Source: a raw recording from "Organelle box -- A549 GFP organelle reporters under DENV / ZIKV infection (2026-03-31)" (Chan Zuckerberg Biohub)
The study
Live A549 human lung adenocarcinoma cells, each well carrying one GFP-tagged organelle marker, were imaged in 3D every 6 h on a spinning-disk confocal. There were four conditions: two uninfected replicate wells, Dengue virus and Zika virus. The collection lets organelles be compared with and without infection; filming began a few hours after virus was added to the infected wells, dose not given.

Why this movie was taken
It is one uninfected control field, well B1, one of 18 uninfected fields with this marker (wells A1, B1); it was not chosen for what it shows. Left: GFP-SEC61B, marking the endoplasmic reticulum, as a maximum projection that may not span the whole cell depth (gamma 0.7; brightest parts can saturate). Right: label-free phase, one plane, of the same field. 0.352 µm per pixel. Only 4 frames, at 0, 6, 12 and 18 h after the first, so cells can move, divide or detach unseen between them. Contrast is fixed; no bleaching, drift or focus correction was added. Fields of one well may overlap and are not independent replicates.

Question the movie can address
Without virus, what do the cells and their SEC61B signal look like at each time point, and what, if anything, differs between frames?

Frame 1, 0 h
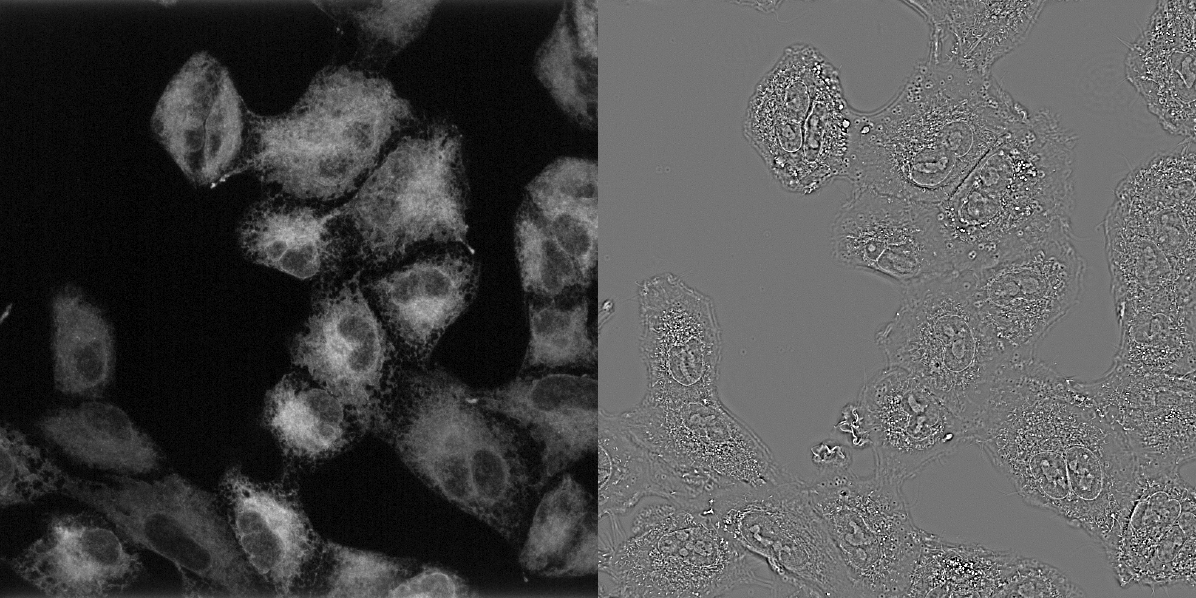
These A549 lung carcinoma cells carry GFP on SEC61B, a small tail-anchored subunit of the Sec61 translocon, the channel through which ribosomes feed new secretory and membrane proteins into the endoplasmic reticulum. The tag therefore reports where ER membrane lies, including the continuous outer nuclear membrane, but not how fast proteins are being translocated. Dengue and Zika viruses are known to use this translocon and to fold ER membrane into replication compartments; this uninfected field instead probes how much ER and cell shape vary without virus.

At the start the cells are spread and attached in a loose, subconfluent sheet, with nucleoli visible in phase and no clear mitotic figure. The ER is densest beside the nucleus, often on one side, and thins outward into a lacy network; at some margins phase shows thin lamella reaching beyond the detectable ER. Nuclei are dark and finely rimmed by nuclear envelope. Several cells have lobed or multiple nuclear profiles, including one small nucleus beside a larger one, consistent with the unstable genome of this line. Signal differs between neighbours, probably from unequal expression and cell thickness, so a bright juxtanuclear ER mass already exists without infection.

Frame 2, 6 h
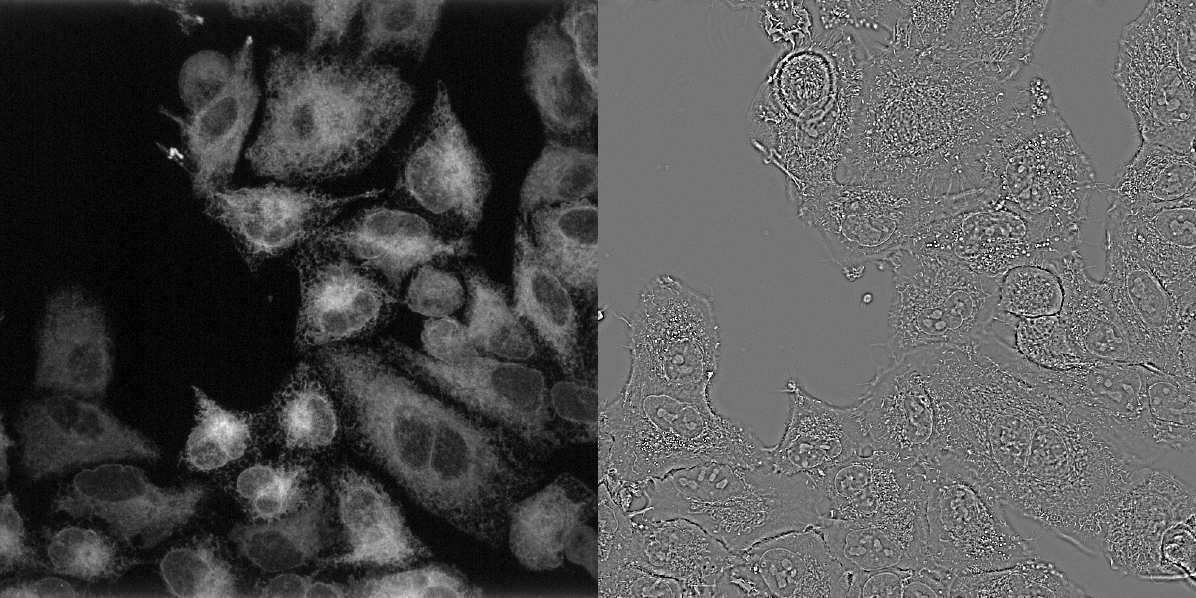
Over these 6 h the uninfected cells have become more numerous as well as rearranged. Cells now cover about three quarters of the field, up from under two thirds, and number roughly 37 instead of 27, counting those cut by the edges. Migration, division and entry from outside could all contribute, and the gap is too long to separate them. Several cells have tapered or pointed bodies, and more small, ER-bright cells occupy the lower centre. The ER follows each new shape, probably by sliding and extending along microtubules. In one central cell, strands radiate from the bright mass beside a lobed nucleus, as expected if the ER is organised around a centrosome.

At least three bodies now look rounded, with strong phase edges: one lying on a spindle-shaped neighbour at the upper left, one at the lower right edge, and one in the centre pressed against a compact cell that has a nuclear rim. The central one has patchy SEC61B nearly throughout and no distinct nucleus. Mitosis remains possible, but mitotic cells of another human line show a spindle-sized zone free of GFP-Sec61β (PMC9066052), and none is clear here, although a projection could hide it; loosened attachment is an alternative.

The large binucleate cell appears to persist, its two nuclei still pressed together with a bright line of nuclear envelope between them, so this is not a brief stage of division. Rounding and compact, bright ER therefore occur without virus.

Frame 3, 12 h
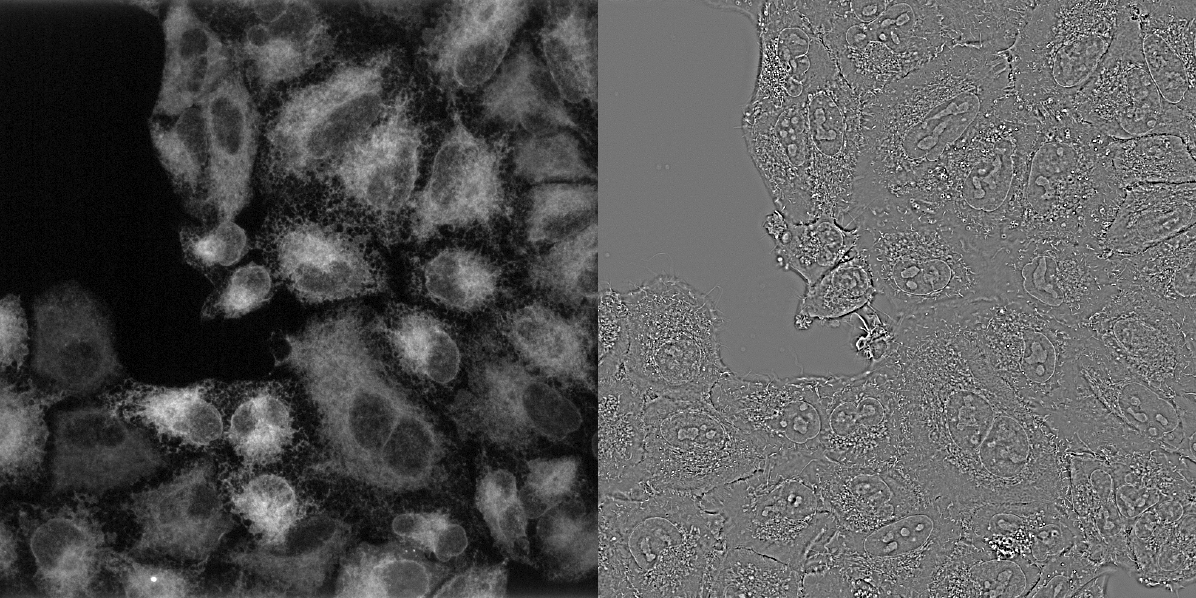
The uninfected cells have advanced into open space, so the sheet now covers about 86% of the field, up from about 76%, and the gap has shrunk. Cell number has risen too, to roughly 40, so extra cells, and not only broader ones, could be filling the space. The polygonal mesh of ER tubules seen earlier at thin margins now borders more cells, while dense ER stays beside the nucleus. That mesh probably reflects tubule extension and fusion at three-way junctions, made easier to see by thinness.

None of the cells that were rounded at 6 h can still be recognised as such; flattened cells with clear nuclei occupy those areas, which fits division and re-spreading but also simple reattachment. Two small, compact cells now sit at the gap edge with intact nuclei, bright juxtanuclear ER and strong phase borders. They could be recent daughters or poorly attached cells, and the bleb-like material nearby leaves stress possible.

The binucleate cell persists, its shared nuclear boundary intact, and now reaches a narrow ER-containing tip toward the gap. Its nuclei look roughly a third larger in outline than at 0 h, which could mean flattening, growth through the cell cycle, or both.

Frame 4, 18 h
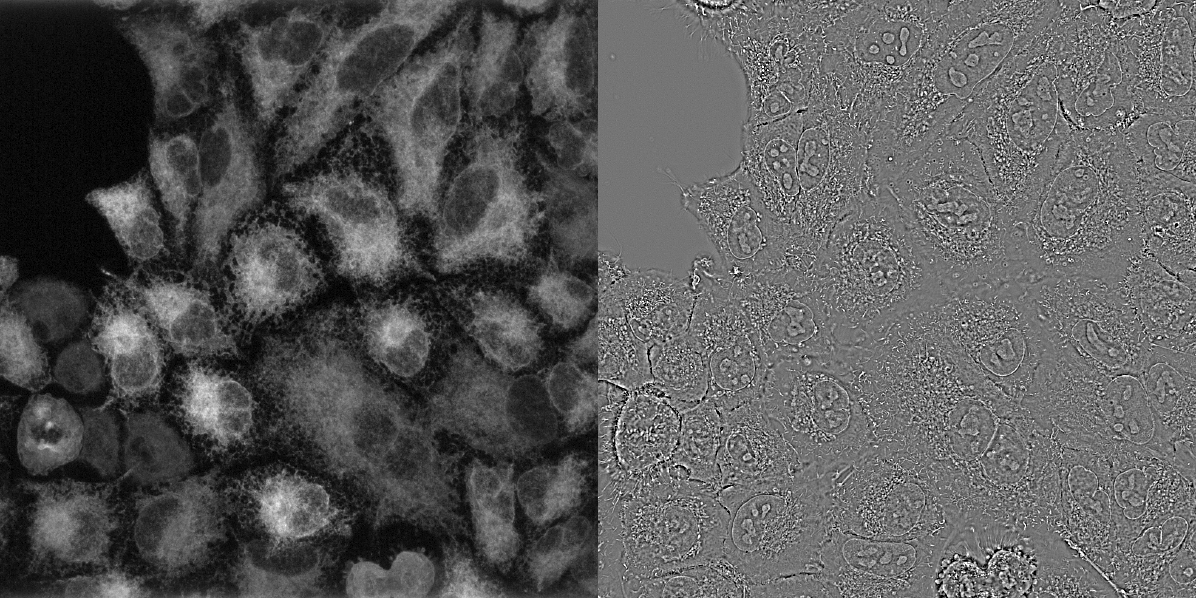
The uninfected sheet keeps closing the gap, to about 92% cover, while some cells appear to divide. Roughly 46 cells are now in view. Cells bridge the former lower bay, and flattened cells with reticular ER occupy the area where the two compact cells sat. If these are the same cells, they re-spread, which makes lasting stress less likely.

At the lower left, one cell has rounded up with a strong phase border and fine fibres still reaching the substrate. Its ER is excluded from a plate-like zone about 11 by 6 µm, with a bright spot and a bright band on opposite sides and another patch farther off. Phase shows short rods lined up across that zone, so this is probably a metaphase cell with chromosomes on the plate and ER gathered toward the spindle poles, although neither spindle nor chromosomes are labelled. GFP-Sec61β is likewise absent from a spindle-sized zone in other mitotic human cells (PMC9066052).

At the bottom edge, two rounded lobes remain joined, with surface blebs and retraction fibres, probably a cell in or just after cytokinesis, although blebbing death is possible. Two more rounded cells are cut by the top edge. Two dim cells recognisable at 0, 6 and 12 h have given way to about four smaller dim ones in neighbouring pairs, as expected if daughters inherited low expression.

The binucleate cell still has paired nuclei in phase. Its ER is about as bright on average as at 12 h but hazier over the nuclei, while many neighbours stay sharp, so a change in its own height or local focus is more likely than lost ER. Uninfected ER therefore varies with spreading, apparent division and expression.

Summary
SEC61B sits in the membrane of the ER, where its translocon admits newly made proteins, so the GFP tag maps a network that must fit each cell's changing shape. At 0 h these uninfected A549 cells formed a loose sheet covering about 64% of the field, with ER dense beside the nucleus, thinning outward into a tubular mesh and continuing around it as the nuclear envelope. By 6 h cover was about 76%, the largest step of the series; cells had changed shape and position, more were in the field, and some had rounded. By 12 h cover was about 86% and the rounded cells could no longer be recognised. By 18 h it was about 92%, with open space only at the upper left. One rounded cell had ER excluded from a plate-like zone and bright on both sides of it, probably metaphase; a two-lobed pair suggested cytokinesis. Cell number rose from roughly 27 to 46, at least in step with cover, so the gap filled with more cells and not by spreading alone. Division and arrival could both supply them, and the 6 h gaps prevent apportioning it. Throughout, most flattened cells kept juxtanuclear ER, peripheral network and an intact nuclear rim.

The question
The movie answers the descriptive question clearly for this field, but explains the differences only partly. All four frames show flattened cells with reticular, juxtanuclear-rich ER and strong differences in brightness between neighbours. What differs is cell density and gap size (0 to 18 h), cell shape (most obvious from 0 to 6 h), and the incidence of rounded cells (6 and 18 h). Mean SEC61B signal within the sheet rises about a fifth, against 6 to 8% in two other uninfected fields, perhaps because the mix and thickness of cells change; no steady change in ER organisation is evident. Without virus, dense juxtanuclear ER, lobed nuclei and rounding all occur, so none alone would indicate infection. Large, near-saturated SEC61B clumps are different: they built up in several cells of one Dengue and one Zika field of this experiment, whereas three uninfected fields, including this one, had at most a few isolated bright spots, with no build-up. Division, entry from outside and death cannot be separated, and one field cannot represent all controls or show what virus does.

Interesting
1. A large binucleate cell, apparently the same one, keeps paired nuclei at all four times, suggesting failed cytokinesis or fusion rather than late division. I am fairly confident it persists, but not of its origin. Its nuclei look about a third larger by 12 h, from flattening or growth. Its ER at 18 h is hazier but not dimmer overall, pointing to height or local focus. Frequent imaging with DNA and membrane markers, plus full-depth ER volume, would test this.

2. Two dim neighbours, recognisable from 0 to 12 h, are replaced by about four smaller cells of similar dimness at 18 h. Daughters may inherit low SEC61B expression, making brightness a lineage trait; moderately likely, since arrivals are not excluded. Lineage tracking every 10 minutes, with total SEC61B staining, would separate inherited tag level from real ER amount.

3. The rounded cell at 18 h has bright SEC61B on opposite sides of a plate-like zone that lacks it, and phase shows short rods across that zone. ER may gather toward spindle poles and be kept off chromosomes, as in the spindle-sized zone free of GFP-Sec61β seen in other mitotic human cells (PMC9066052). I think metaphase is likely, but the pole assignment is tentative, because a projection can stack folded membrane. Live DNA and tubulin labels, with single optical planes, would decide.

